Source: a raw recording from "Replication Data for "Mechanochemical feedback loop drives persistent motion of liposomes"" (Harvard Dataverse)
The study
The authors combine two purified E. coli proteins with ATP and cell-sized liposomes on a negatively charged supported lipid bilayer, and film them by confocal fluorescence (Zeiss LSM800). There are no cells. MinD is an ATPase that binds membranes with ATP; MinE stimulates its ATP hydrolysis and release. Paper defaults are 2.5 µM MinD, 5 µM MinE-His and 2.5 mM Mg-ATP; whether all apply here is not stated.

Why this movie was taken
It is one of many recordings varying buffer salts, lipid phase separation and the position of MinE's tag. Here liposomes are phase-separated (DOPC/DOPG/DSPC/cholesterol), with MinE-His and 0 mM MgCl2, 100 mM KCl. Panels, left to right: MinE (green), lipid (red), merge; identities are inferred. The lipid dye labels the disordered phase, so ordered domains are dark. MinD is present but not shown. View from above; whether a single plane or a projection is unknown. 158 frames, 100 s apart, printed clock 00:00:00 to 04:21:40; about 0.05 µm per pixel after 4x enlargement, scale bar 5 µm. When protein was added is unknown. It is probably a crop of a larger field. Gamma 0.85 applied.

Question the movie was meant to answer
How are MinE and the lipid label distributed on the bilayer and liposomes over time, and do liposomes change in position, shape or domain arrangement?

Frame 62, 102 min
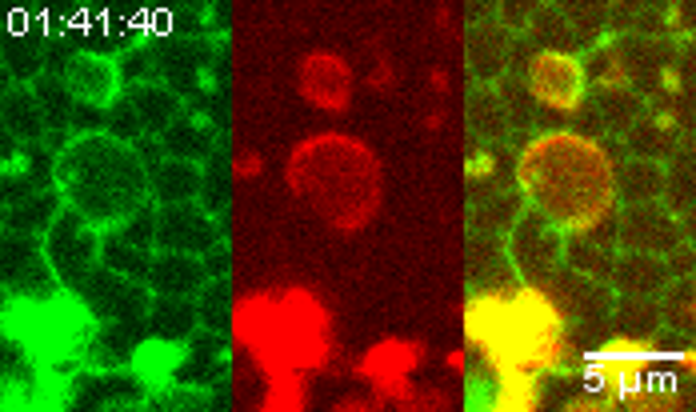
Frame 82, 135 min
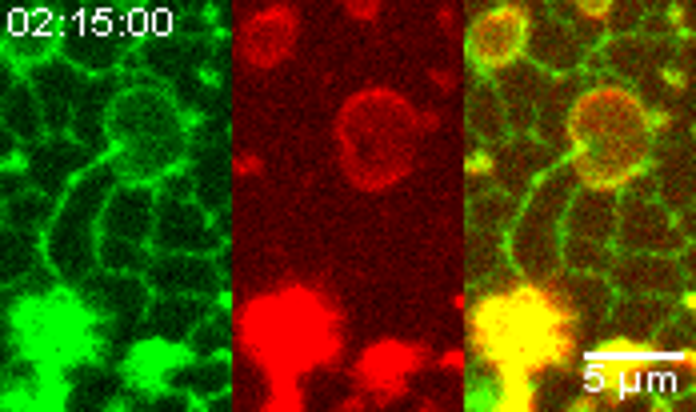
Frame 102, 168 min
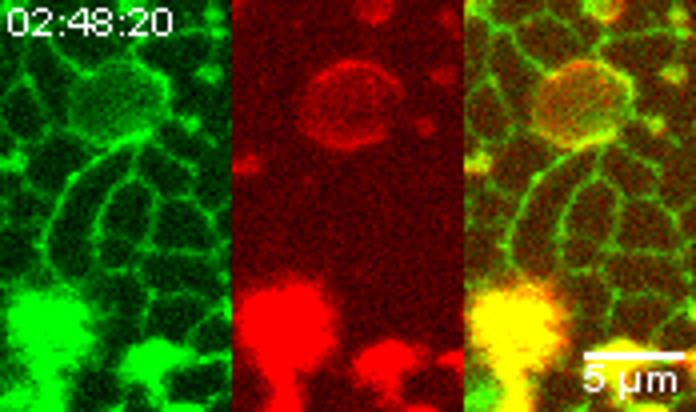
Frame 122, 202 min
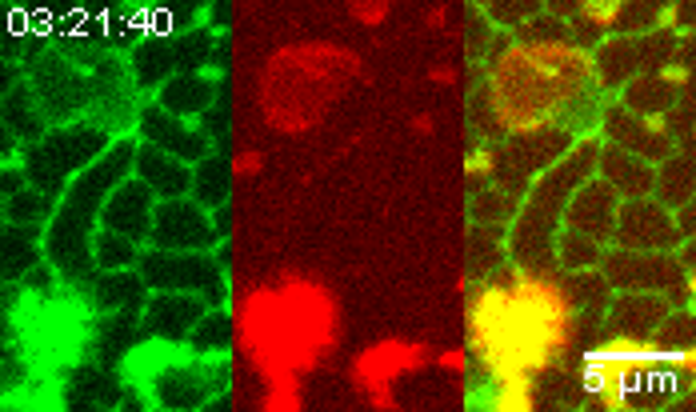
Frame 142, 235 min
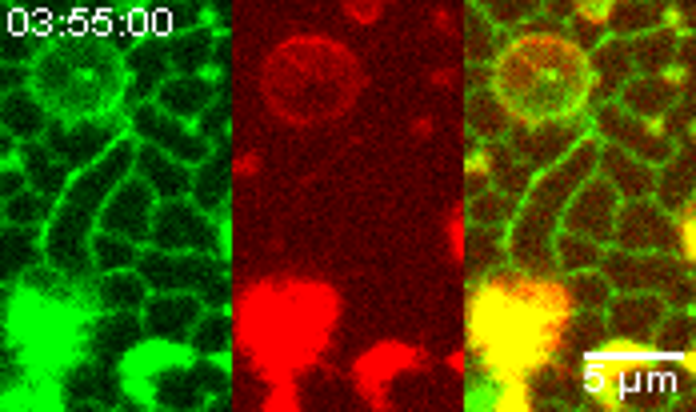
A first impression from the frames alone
The Min mesh behind the vesicle is ordered along its path, with elongated compartments and nested arcs converging on the contact. Seen: compartments away from the path stay roughly polygonal, but those in the wake become long and curved, with walls roughly parallel to the trailing line and meeting at the vesicle base. This layout lasts for more than an hour. Inference: the moving contact writes orientation into a quasi-stationary reaction-diffusion pattern, by pulling walls with it or by seeding them at its rear. The coupling would then run from liposome to pattern as well as from pattern to liposome.

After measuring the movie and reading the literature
Moving liposome leaves protein mesh lined up behind
In two films measured before and after, one liposome each, the bacterial MinE protein mesh behind a creeping liposome has walls running along its path that then stay in place for over an hour, but leftover strands of liposome membrane may cause much of this.

On a flat membrane the bacterial proteins MinD and MinE form a nearly stationary honeycomb. Does a liposome creeping across it leave the honeycomb ordered?

The decisive controls are missing: no inert bead, no vesicle without lipid strands, no model. The claim is therefore limited to what is seen. In 2 of 6 movies, one vesicle each, walls lie along the path after passage and not before. A third (3838-7) shows it afterwards only, 3739-3 partly, 3739-6 cannot test it, and 3838-2 shows no ordered wake.

In the main movie, alignment on vacated membrane rises to +0.59, is +0.36 to +0.37 at frames 102-118 and ends at +0.22. Never-crossed flanks stay between -0.08 and +0.04. Two walls remain attached to the retreating vesicle edge and lengthen, then hold position within a pixel for over an hour. Elongation as a general property of the wake is not upheld: one crescent is long, and most other compartments are ordinary.

In Fig-5 a 7.6 um vesicle moves 11 um. The one patch measurable on both sides of passage goes from about zero to +0.69, settling at +0.42. Inner walls appear as the rear edge passes and shift by 0.16 um or less over about 2.3 hours; cross-walls later make a ladder. Closed compartments are no longer than elsewhere.

Other measurements speak against a simple reading. Fig-5's outermost walls carry lipid and MinD, so they are probably membrane drawn from the vesicle. With them cut out, alignment goes +0.17, +0.60, then down to +0.20; in the narrowest strip it does not rise. Unswept patches next to that vesicle reach +0.36 and -0.56 for a time. Some walls reappear near their earlier positions, so erasure of the mesh under the vesicle is not established. The rails bend inward while attached, which is pulling; the inner walls stay still, which favours seeding. Growth from a receding edge and orientation by lipid rails both remain likely, probably together.

Data handling: the main movie's plane or projection is unknown, Fig-5 averages 2-3 planes with smoothing, and I averaged 3-7 frames. These blur walls but would not turn them along one path; vesicle rim haze may raise the earliest values. The files are crops chosen by the authors around liposomes, so frequency cannot be judged and earlier tracks outside the crop are hidden.

The paper could not be opened; its title states the general feedback and it probably shows these images. The nearest paper opened, PMC6117030, has fixed edges orienting Min waves. What remains as new is a stationary oriented mesh behind a moving contact.

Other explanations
1. Liposome membrane left behind (rails, tethers) orients or forms the aligned walls (about 60% that it contributes substantially; not exclusive with the above). For: Fig-5 rails carry lipid (36-42 vs about 24) and MinD (image); alignment falls as the corridor narrows from 0.8R to 0.45R. In the main movie a red tether is seen at frame 45, and the outer arc has red 4-42 units above its sides, patchily. Against: many arc rows exceed their sides by only 4-14, near the 7 found on ordinary walls (bleed-through level); most inner Fig-5 walls are near background lipid, but one is raised (32.8); lipid is also raised on a far flank (28-42), so the channel is not clean; rails align the mesh just outside them only weakly (left +0.15, right about 0).
2. Pulling of walls (about 20%, for rails only more likely). For: inward bending of rails. Against: stationary inner walls.
3. Order already present, guiding the vesicle (about 15%). Against: about 0 ahead in the wide Fig-5 corridor and main movie. For: narrow Fig-5 strips read +0.17 and +0.24 before passage; 3838-7 read +0.34 to +0.68 in the visible track early on.
4. Chance or measurement bias (about 5% for main and Fig-5 wide corridor). Random Fig-5 windows: mean 0.02, SD 0.12, n=116, 95th percentile 0.16, 99th 0.48, maximum 0.54; older tracks remain in that field. Unswept Fig-5 flanks reach +0.36 and -0.56 near the vesicle before settling near 0. Values near +0.20 are therefore not distinguishable from background.
5. Imaging or processing: the haze and rim of the vesicle could raise the first values after passage (margin 0.4-0.6 um, small masks). It cannot explain values an hour later, far from the vesicle.

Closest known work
- Nearest opened: PMC6117030. Min waves align with narrow membrane patches and respond to grooves because edges change protein levels. Same: geometry orients Min patterns. Differs: fixed edges and travelling waves. Left as new: a moving contact followed by a stationary oriented mesh, seen in 2 measured movies.
- PMC7438520 (opened): block-copolymer lamellae nucleate at stripe edges, align parallel and propagate inward. Same as the rail rival. Differs: polymer, fixed edges.
- PMC6373535 (opened): theory of Turing patterns on growing surfaces; anisotropic growth changes the pattern. Differs: no moving object, no experiment.
- PMC6158289 (search abstract only): MinDE patterns redistribute membrane-attached proteins. Differs: direction is pattern to cargo.
- Source paper, Nature Physics 2023 (doi 10.1038/s41567-023-02058-8; no PMC id, not opened): same system and data; may already contain this.

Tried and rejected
- Compartment aspect ratio: no difference, few wake compartments, crescent cut by watershed.
- First tracker followed 56 of 158 frames; the replacement followed 126, all from frame 33.
- Random-window null in Fig-5 contains older tracks, so it is only a rough bound.
- Excluding rails in Fig-5: transient gain only; narrowest strip no gain.
- 3838-7 baseline not clean.
- Fig-5: only one of three patches has both before and after values; the first has after only, the third before only.
- 3739-3, 3838-2 and 3739-6 judged by eye, not measured. In 3739-3 a tall compartment column lies outside the vesicle's visible track, a possible counterexample.
- Stage drift in Fig-5 not measured separately. 3841-4 and 3739-4 not opened. No analysis calls were left at the final check.

